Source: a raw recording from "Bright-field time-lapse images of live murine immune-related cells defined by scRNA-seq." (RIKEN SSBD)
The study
The depositors filmed single live mouse cells without labels, then isolated each with an automated cell picker and profiled it by single-cell RNA sequencing, which gave its type. One set covers three cell lines (T cell, leukemia, hematopoietic progenitor), the other primary blood CD4+ T, CD8+ T and B cells.

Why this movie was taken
It is one of many single-cell recordings, made to pair bright-field movies with sequencing-defined types, and was not chosen for any event. This cell was assigned to the leukemia line; the three lines were apparently imaged as a mixture (inferred from the file name). No treatment, stimulus or control is recorded; medium, temperature and substrate are unknown. Greyscale transmitted light, 20x objective, one focal plane: brightness is optical contrast and depends on focus, not a reporter. There are 30 frames, 1 min apart, 0 to 29 min. The field is a 32 x 32 µm crop, enlarged 4x to 0.08 µm per pixel, with fixed contrast. The crop appears re-centred on the cell in each frame, so travel cannot be read from position, and surroundings may shift. Any other cell in view is of unknown type.

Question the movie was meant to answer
What do the shape, outline and internal texture of this cell look like over 29 min, and do they change?

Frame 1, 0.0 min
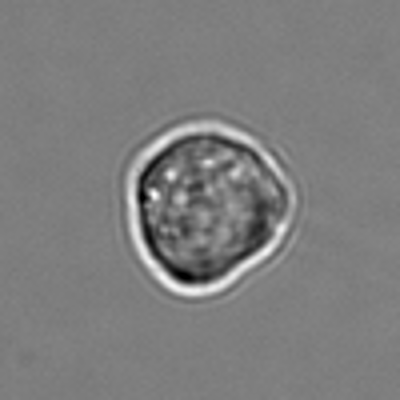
This is a single living mouse leukemia cell, a blood-lineage cell that in culture normally grows unattached or loosely attached. Its outline reflects a balance between the contractile actomyosin cortex beneath the plasma membrane, which with membrane tension rounds the cell up, and local actin polymerisation or cortical weakening, which lets the edge push out as ruffles or blebs. Inside, a large nucleus usually fills much of a leukemic blast, leaving limited cytoplasm for mitochondria, vesicles and lipid droplets. With no label or stimulus, the recording probes how far this resting machinery remodels shape and texture over half an hour, in a cell whose type was later assigned by sequencing.

At the start the cell appears intact: its membrane forms a continuous, sharply refracting boundary about 13 µm across. The cortex is not evenly rounded, because one side bulges into a blunt corner flanked by a flattened to slightly concave edge, suggesting local protrusion or uneven cortical tension; one frame cannot say which, or whether it is moving. Small, highly refractile granules cluster on the side away from the bulge, probably lipid droplets or vesicles. The smoother, mottled interior may include the nucleus, but no nuclear envelope can be traced, and nothing indicates division or death.

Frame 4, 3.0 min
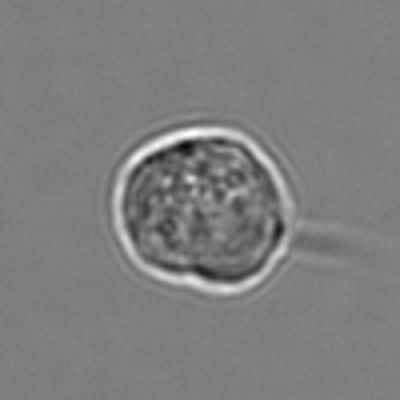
The cell is actively reshaping its cortex, so the uneven outline at the start was one moment in a changing shape. Its bulge appears at a new place each minute. By 1 min the blunt corner has subsided and the cell is about 14 by 12 µm, with a granule-poor end pushed out on a neighbouring flank; by 2 min a tapered bulge stands opposite the former corner. A curved boundary then separates this bulge's largely granule-free cytoplasm from the granular interior, as expected if membrane lifts off the cortex and pressure drives fluid in ahead of organelles. By 3 min it has rounded off and a shallow notch indents a neighbouring edge, perhaps a contracted patch of actomyosin. Separate blebs would give this sequence, but so could one bulge travelling round the edge, or the cell turning by about a quarter between 1 and 2 min: the outlines match after such a turn, although the internal texture does not.

From 1 min a faint, broad strand meets the cell near the former corner, clearest at 3 min and running out of view. It may be an out-of-focus membrane protrusion or tether, but an external fibre is possible. Granules dim and reappear, probably moving through focus. Overall size barely changes, arguing against swelling or lysis.

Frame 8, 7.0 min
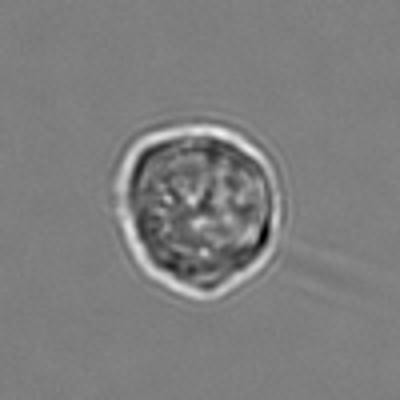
The cortex keeps yielding and recovering, now with repeated bulging on the side facing the strand. By 5 min a small corner bulge, smoother than the granular interior, stands out there beside a flattened edge. A minute later it is no longer distinct, and the cell is lobed, with indentations on two sides; by 7 min these have smoothed out, leaving a compact body with one blunt point. Growth and loss within about a minute or two fit blebbing, in which actin and myosin reassemble under detached membrane and pull it back, but frames a minute apart cannot exclude actin-driven ruffling.

The strand stays on the same side, which makes large in-plane rotation a less likely cause of these shape changes if it is attached. It has swung and become fainter since 3 min, yet at 7 min it still runs up to the cell's refracting boundary. The optical fringe there hides any junction, so a tether or trailing process remains plausible but unproven. The granules keep rearranging, probably through cytoplasmic flow and focus shifts, while the boundary stays continuous and overall size similar.

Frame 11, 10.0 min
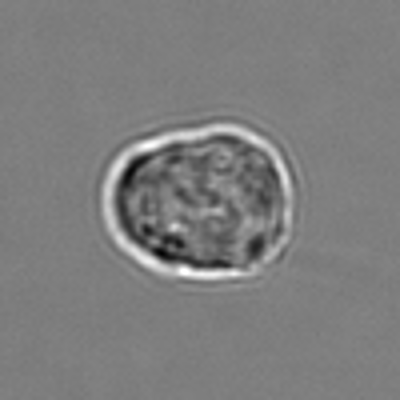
The cell briefly concentrates its reshaping at one site on the strand-facing side, and the strand itself changes. At 8 min the cortex opposite the strand is indented, probably by local contraction, and a rounded bead sits on the strand about 3 to 4 µm from the cell edge. A bead favours a deformable membrane process over a plain external fibre, though a particle stuck to a fibre could look similar. A minute later the bead is gone from the strand and a knobbed protrusion roughly 4 µm long stands out beside the strand's usual approach, its base interrupting the sharp cell boundary. Pressure from actomyosin contraction could push cytoplasm through weakened cortex there, but the knob is lobed and structured inside, unlike a simple smooth bleb. Clustered blebs, a small uropod-like tail, or strand material drawn in with its bead are all possible.

By 10 min the distinct knob is gone, leaving a faint, thin edge and a dark spot just inside. Retraction with rebuilding of the cortex is likely, though shedding or movement out of focus cannot be excluded. The body is now elongated, about 15 by 12 µm, instead of nearly round. A faint strand persists on this side, its attachment still unresolved.

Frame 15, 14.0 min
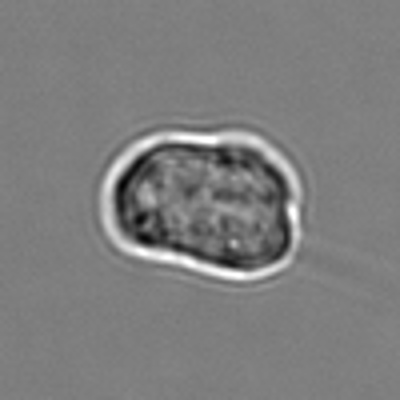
The cell now holds an elongated shape, about 16 by 12 µm, while smaller parts of its cortex keep giving way and recovering. At 11 min the strand-facing corner has a smooth, granule-free cap beyond the darker inner boundary, as expected if membrane lifts off the cortex and fluid enters first. By 12 min the cap is no longer distinct, probably because actin reassembled beneath it, and a thin-edged, crinkled bulge rises on one long side. By 13 min that bulge is smoother and shallow indentations on both long sides form a waist, possibly from actomyosin contraction. At 14 min the waist is weaker and a sharp notch appears on the strand-facing edge.

Dark granules stay gathered in the narrower end opposite the strand, bordered at 13 min by a curved line that may be the nuclear margin. This arrangement suggests mild polarity, but cannot show front, rear or migration. The strand keeps meeting the same end through these changes, making attachment more plausible but not proven.

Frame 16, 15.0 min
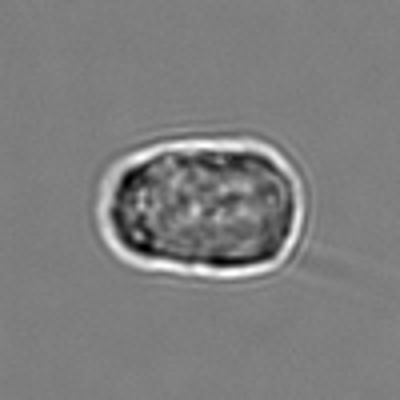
The cell evens out its cortex without rounding up. The sharp notch on the strand-facing edge is gone within a minute and that end is now a smooth dome, while the waist has relaxed to a shallow dent on one long side. Local contraction probably eased there, letting internal pressure push the edge out. A thin curved line now runs just inside the dome, close to where the notch was. It could be former cortex left behind as the membrane moved outward, as in blebbing, but a nuclear margin or optical fringe could look similar.

The body remains about 16 to 17 by 11 µm, so the elongation outlasts the smaller bulges and dents; some longer-lived asymmetry in the cytoskeleton or weak attachment to the substrate may hold it. Dark granules stay in the end opposite the strand, supporting the mild polarity, while mid-cell texture has rearranged, through flow or focus. The strand still approaches the same corner.

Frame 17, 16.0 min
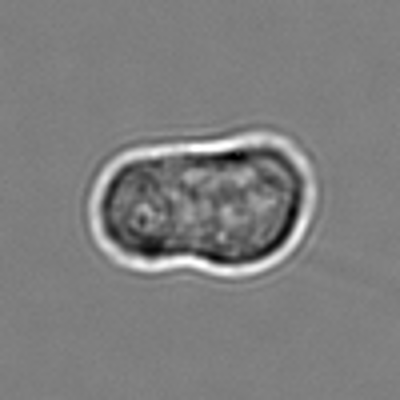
The cell squeezes its middle again and lengthens to about 18 µm. The shallow dent left at 15 min deepens into a clear indentation, and the opposite long side becomes slightly concave, so a waist forms between two rounded lobes. A band of actomyosin contracting there would push cytoplasm toward both ends, and the strand-facing lobe bulges at the corner away from the strand. Both lobes could instead be expanding around a passive middle. The waist at 13 min partly relaxed within a minute, and no separated chromosome masses are visible, so this is weak evidence for cytokinesis.

The end opposite the strand becomes smoother and rounder. Its dark patches thin out along much of the edge, leaving a compact, ring-like granule cluster surrounded by curved lines. Inflowing cytoplasm may have displaced the granules, but a focus shift could produce similar rings, so the mild polarity is less clear now. The strand is fainter and its contact with the cell cannot be resolved.

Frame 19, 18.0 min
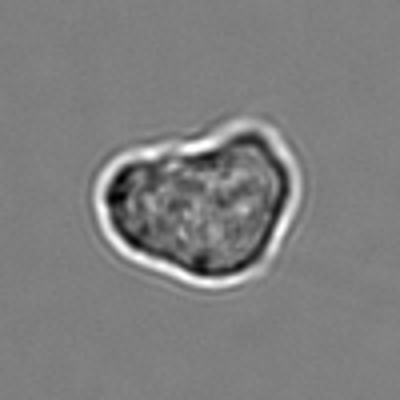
The cell relaxes its waist and redistributes its volume toward the strand-facing end, becoming a shorter, broader wedge. The deep indentation has largely opened by 17 min, before much shortening. By 18 min the body is about 16 by 13 µm, with one corner pushed out on the side away from the strand and a flatter edge running from it toward the strand's approach. Contraction probably eased at mid-cell and shifted to the long side beside that corner, where the outline is now indented, helping drive cytoplasm into the bulge; local actin growth could also extend it. Such a quickly reversed waist argues further against cytokinesis.

Dark patches return to the narrow end at 17 min and lie closer to its edge by 18 min, so their earlier thinning was temporary and the mild polarity persists. A curved line still follows inside the changing strand-facing edge, making a nuclear margin or optical fringe likelier than the abandoned bleb cortex suggested earlier.

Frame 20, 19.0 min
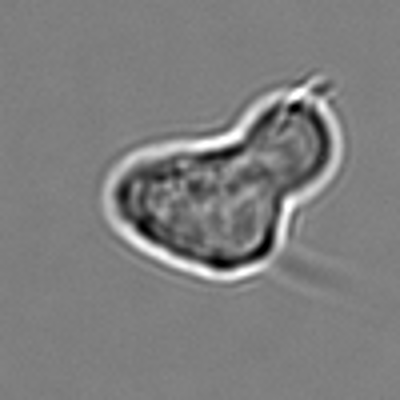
The cell drives its earlier corner bulge out into a large rounded lobe, about 8 µm across, in a single minute, stretching to roughly 19 to 20 µm. The broad corner at 18 min is probably where cortex weakened, letting contraction elsewhere push cytoplasm through. The main body narrows as the lobe fills, which fits redistribution of volume rather than growth. A neck about 7 µm wide, indented on both sides, suggests a contracted or unyielding cortical ring. The lobe's smooth outline and sparse granules favour a large bleb or pressure-driven lobopod over a thin actin ruffle. Its unequal size, sudden outgrowth and lack of visible chromosome masses give little support for cytokinesis.

A small, two-pronged refractile structure sits at the lobe's tip; it may be filopodia-like projections, a membrane fold or debris. The strand is clear again at the original body corner, not on the new lobe, which strengthens the case for attachment there. Dark patches still border the narrow end, so the mild polarity persists.

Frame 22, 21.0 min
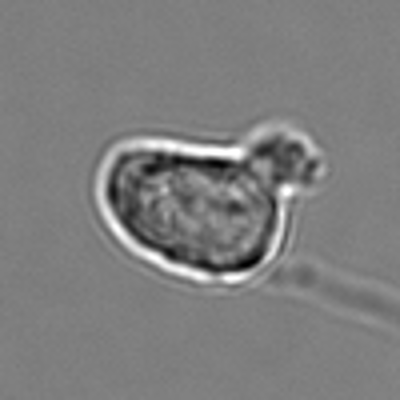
The cell pushes its lobe further, then pulls most of it back, completing what looks like a large bleb cycle within a few minutes. At 20 min the cell reaches about 22 µm, and the lobe carries a smooth, thin-edged cap about 6 µm across beyond a dark band at its base. The band could be cortex left behind as membrane detached and fluid filled the cap. By 21 min the lobe has shrunk to a crumpled knob on a neck about 4 µm wide. Actin and myosin probably reassembled under the membrane, folding it as cytoplasm returned to the body, now a plumper oval; in other blebbing cells a reformed, contracting cortex drives retraction (PMC9337749). Tilting out of focus could exaggerate the shrinkage, and the two-pronged tip structure is no longer visible.

Meanwhile the strand at its original corner is more distinct than at any earlier time, probably because it lies nearer the focal plane. At 21 min it carries a rounded bead about 3 µm from the cell edge, much like the one at 8 min. Recurring beads favour a membrane tether or trailing process over a bare fibre, although debris remains possible and the bright fringe hides the junction. The retraction further disfavours cytokinesis.

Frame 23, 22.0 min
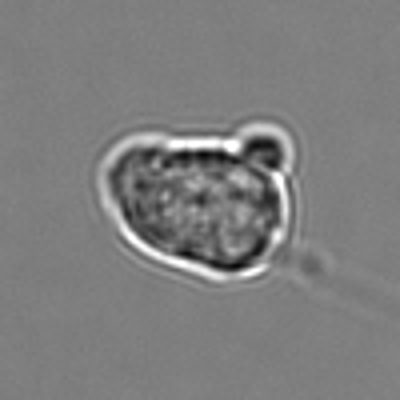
The cell continues reeling in the large lobe. What remains at the same site is a rounded bulge about 4 µm across, down from a crumpled knob of 6 to 7 µm a minute earlier, with a smooth outline instead of a folded one. A thin, curved boundary crosses its base in line with the body's edge, so the main cortex now appears nearly continuous beneath it. Actin and myosin have probably pulled most of the membrane back, leaving a last remnant; however, the smooth contour could equally be a small new bleb inflating from the still-weak patch, which one-minute sampling cannot separate. The body stays about 15 to 16 µm long with no shrivelling, so retraction is likelier than shedding. Its texture is more evenly speckled, through cytoplasmic mixing or focus.

The bead remains on the strand, again about 3 µm from the cell, while the strand beyond it has faded. It has therefore stayed near the cell for at least a minute, not been swept past. In other migrating cells, micrometre-sized vesicles form on trailing retraction fibres (PMC9786993), but nothing here identifies this one. The sharp outline is interrupted where the strand arrives, which supports attachment, although overlap could also break it.

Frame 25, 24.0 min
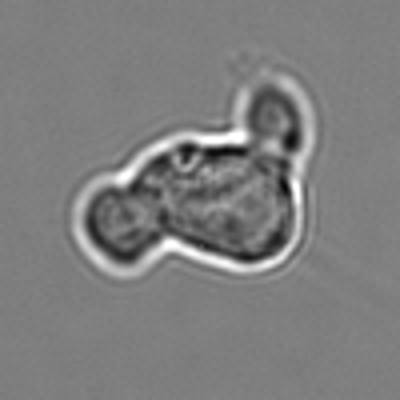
The cell re-expands the site it seemed to be retracting and opens a second one at the opposite end. At 23 min the old bulge is only a faint, blurred stub flanked by indented cortex; by 24 min an elongated lobe about 5 by 7 µm stands there on a narrow base. So the cycle I called nearly complete at 21 to 22 min had not healed this patch; its cortex probably stayed weak or weakly bound to membrane, and contraction drove cytoplasm back through it.

In the same minute, the end opposite the strand balloons into a smooth lobe about 7 µm across behind a pinched neck, while the body between narrows, as expected when pressure spreads through shared cytoplasm. Blebbing at both ends weakens the case for stable polarity. Faint material beyond the first lobe's tip may be the earlier two-pronged structure, out of focus. The bead on the strand is no longer seen by 23 min. The strand itself is faint in both frames but still lies in line with its usual corner, so its fading probably reflects focus and does not show detachment.

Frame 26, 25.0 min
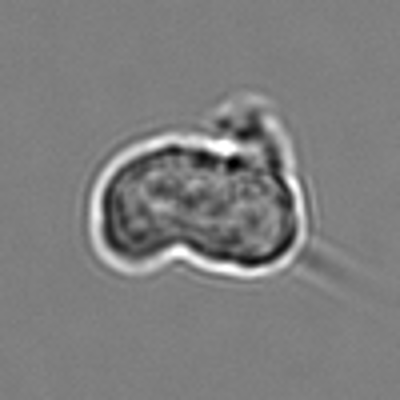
The cell resolves its two lobes in different ways within a minute. Opposite the strand, the lobe is not pinched back: its neck widens from about 5 to 9 µm, almost entirely on one long side, so the lobe becomes the rounded end of a kidney-shaped body about 16 by 10 µm. Contraction at the neck probably eased on that side, letting cytoplasm fill it, while a persistent indentation opposite suggests that a stiffer or still-contracting patch of cortex remains there. Mottled texture now runs through both parts, as expected if their contents are continuous.

The other lobe collapses into a faint-edged, folded remnant with dark spots, much like the crumpled knob at 21 min. Actin and myosin are probably gathering its membrane again, with cytoplasm returning to the body, though tilting out of focus could contribute. Its repeated filling and collapse support a lastingly weak site there. The strand is distinct again at its usual corner, as expected if it stayed in place and had only drifted out of focus.

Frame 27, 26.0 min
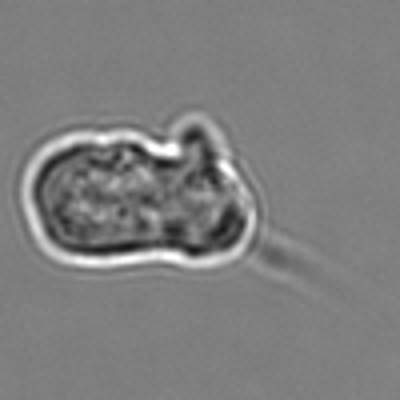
The cell releases the indentation that gave it a kidney shape and keeps filling the end opposite the strand, lengthening to about 18 µm while staying about 10 µm wide. That long side is now almost straight, so the dent was probably a transient contraction rather than the stiffer patch of cortex I suggested at 25 min. Mottled contents extend far into the enlarged end, which fits cytoplasm or organelles flowing in as the constraint eased.

Across the cell, the crumpled remnant shrinks into a smoother peaked knob about 4 µm wide. Its base opens into the body and one flank merges with the outline, as expected if actin and myosin are drawing it in, though a small re-inflation could look similar. A notch beside it probably marks local contraction. The darkest patches now lie near the strand's corner, further weakening stable polarity. The strand still meets that corner, which supports attachment without proving it.

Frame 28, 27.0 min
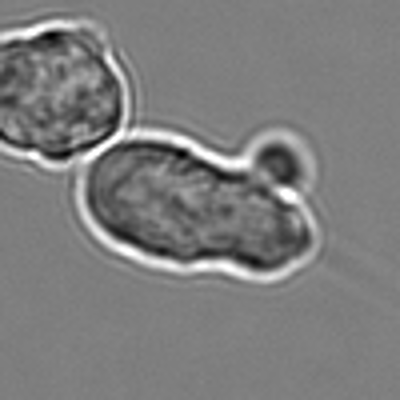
The cell meets a neighbour while its weak cortical patch fills again. The neighbour, of unknown type, presses against or overlaps the end opposite the strand along roughly 4 µm, so adhesion is not established. That space was empty a minute earlier, so the two cells moved relative to each other by crawling, drift or turning. The neighbour is too large, and our cell too undiminished, for it to be a daughter or shed lobe.

Our cell is slimmer, about 19 by 9 to 10 µm, with a renewed shallow dent on one long side, probably from uneven actomyosin contraction. The peaked knob has become a smooth, round bleb about 4 µm across, with a boundary nearly closing its base. Pressure probably re-inflated it, so the retraction I favoured at 26 min did not finish. Its softer rim suggests it lies partly out of focus. The contact end has a smooth rim outside a curved line, perhaps granule-poor cytoplasm or a nuclear margin. The strand is faint again, leaving its attachment unresolved.

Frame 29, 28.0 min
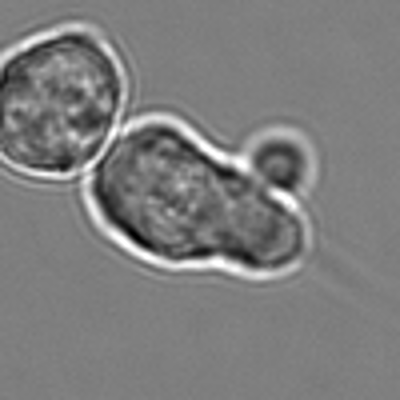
The cell stays against its neighbour and shifts volume toward that end, becoming pear-shaped. The contact end broadens from about 10 to 11 µm while the strand-facing end remains near 7 µm, and the long side bearing the bleb dips in more at mid-cell. Actomyosin contraction there probably pushed cytoplasm toward the neighbour, though a slight roll of the cell could look similar. The contact still spans 4 to 5 µm, and our cell's edge now follows the neighbour's convex face. Such conformity favours real pressing over simple overlap, but a minute of contact cannot show adhesion, and the neighbour's own outline has become rounder too.

The bleb holds its 4 µm width, with inflation and retraction perhaps near balance; its nearly closed base leaves a narrow neck or a loosely held vesicle possible. Coarser speckling fills the broad end while the strand-facing end looks smoother, suggesting organelle redistribution, or a focus change. The faint strand still points to the narrow end without visibly joining it.

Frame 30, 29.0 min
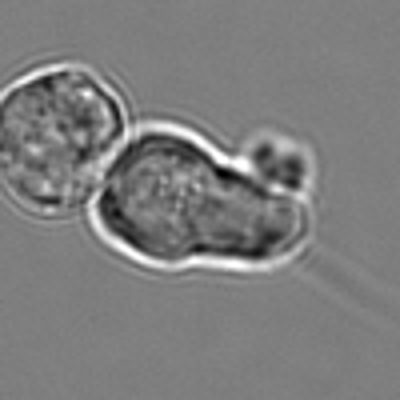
The cell and its neighbour press together along a longer, flatter face, while the weak cortical patch appears to begin another retraction. The contact grows from about 4 to 5–6 µm, and the neighbour's convex face flattens with a corner at one end, so both surfaces now deform. The neighbour has also shifted about 3 µm around our cell's end. Rolling, crawling or drift could do this, and the blurred interface allows some overlap, so adhesion remains unproven.

The round bleb becomes lobed and dark-spotted without clearly shrinking, like the folded remnants at 21 and 25 min. Actomyosin is probably crumpling its membrane before drawing it in, which makes a passive vesicle less likely, though a focus change could contribute. The body stays pear-shaped but has shortened to about 17 µm, from 19 to 20 µm when the contact began, so the cell is drawing itself in, or tilting, as it presses on its neighbour. The strand again meets its narrow end, favouring attachment.

Over 29 min, the cell elongated and repeatedly remodelled its outline without visible lysis or completed division.

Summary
This leukemia cell's outline appears to be set by a contractile actomyosin cortex acting on pressurised cytoplasm: where cortex or its membrane anchoring weakens, the edge bulges, and a reformed, contracting cortex can pull it back. That mechanism is inferred from shape and from blebbing in other cells, where growth takes tens of seconds (PMC9337749), faster than one frame per minute can follow.

The cell began compact, about 13 µm across. Until 9 min, bulges and dents came and went within a minute or two while the body stayed nearly round. Lasting elongation began at 10 min (about 15 by 12 µm) and grew to about 18 by 11 µm with a waist at 16 min, which relaxed by 18 min. At 19 min a lobe about 8 µm wide burst from one corner; it extended the cell to about 22 µm at 20 min and crumpled at 21 min. Protrusions then repeatedly filled and collapsed near that site, while the opposite end ballooned at 24 min and merged into the body. From 27 min a neighbour touched that end. At 29 min the cell was pear-shaped, about 17 µm long, with a lobed remnant, neither lysed nor divided.

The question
The movie answers the descriptive question clearly for outline, but only partly for texture. The cell changes from compact (0 min) to elongated (from 10 min), two-lobed (19 min), kidney-shaped (25 min) and pear-shaped against a neighbour (29 min). A sharply refracting boundary encloses most of the body throughout, though it blurs at protrusions and at the contact. Bright granules at 0 min give way to dark patches near one end at 14 and 19 min, then to fine speckling in the broad end at 29 min. One focal plane cannot separate organelle movement from focus or cell tilt. Of three other recordings of this line, two also show large lobes, while the third stays rounder after an early encounter with another cell; two T-line cells stay smooth and nearly round. The imaging alone therefore does not produce the lobes, but this small sample cannot show what is specific to leukemia cells, and without labels the cause is not reported.

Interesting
First, protrusions recur from 19 to 29 min at one site, roughly 6 to 9 µm from where the strand arrives, suggesting persistently weak cortex or membrane anchoring. I am moderately confident of the recurrence, less of the cause, because the cell may roll. Imaging labelled actin, myosin and ezrin every few seconds, with and without myosin inhibition, would test this.

Second, a faint strand points to the same end in nearly every frame from 1 min and carries a bead at 8, 21 and 22 min. Similar strands leave two of the other leukemia-line cells, in one from the tip of a narrow tail opposite a ruffling front, and neither T-line cell shows one. A membrane tether or trailing retraction fibre is therefore likelier than a stray fibre, but attachment is unproven. Vesicles called migrasomes form on such fibres in other cells (PMC9786993); whether the bead is one is a guess. A membrane dye with z-stacks, followed by cutting the strand with a laser, could settle it.

Third, the neighbour's face flattens against the cell by 29 min, so pressing is likely, but adhesion and any effect on shape are uncertain. Longer uncropped movies of labelled cell lines, with gentle flow or micropipette separation, would distinguish adhesion from chance contact and show whether contact alters blebbing.

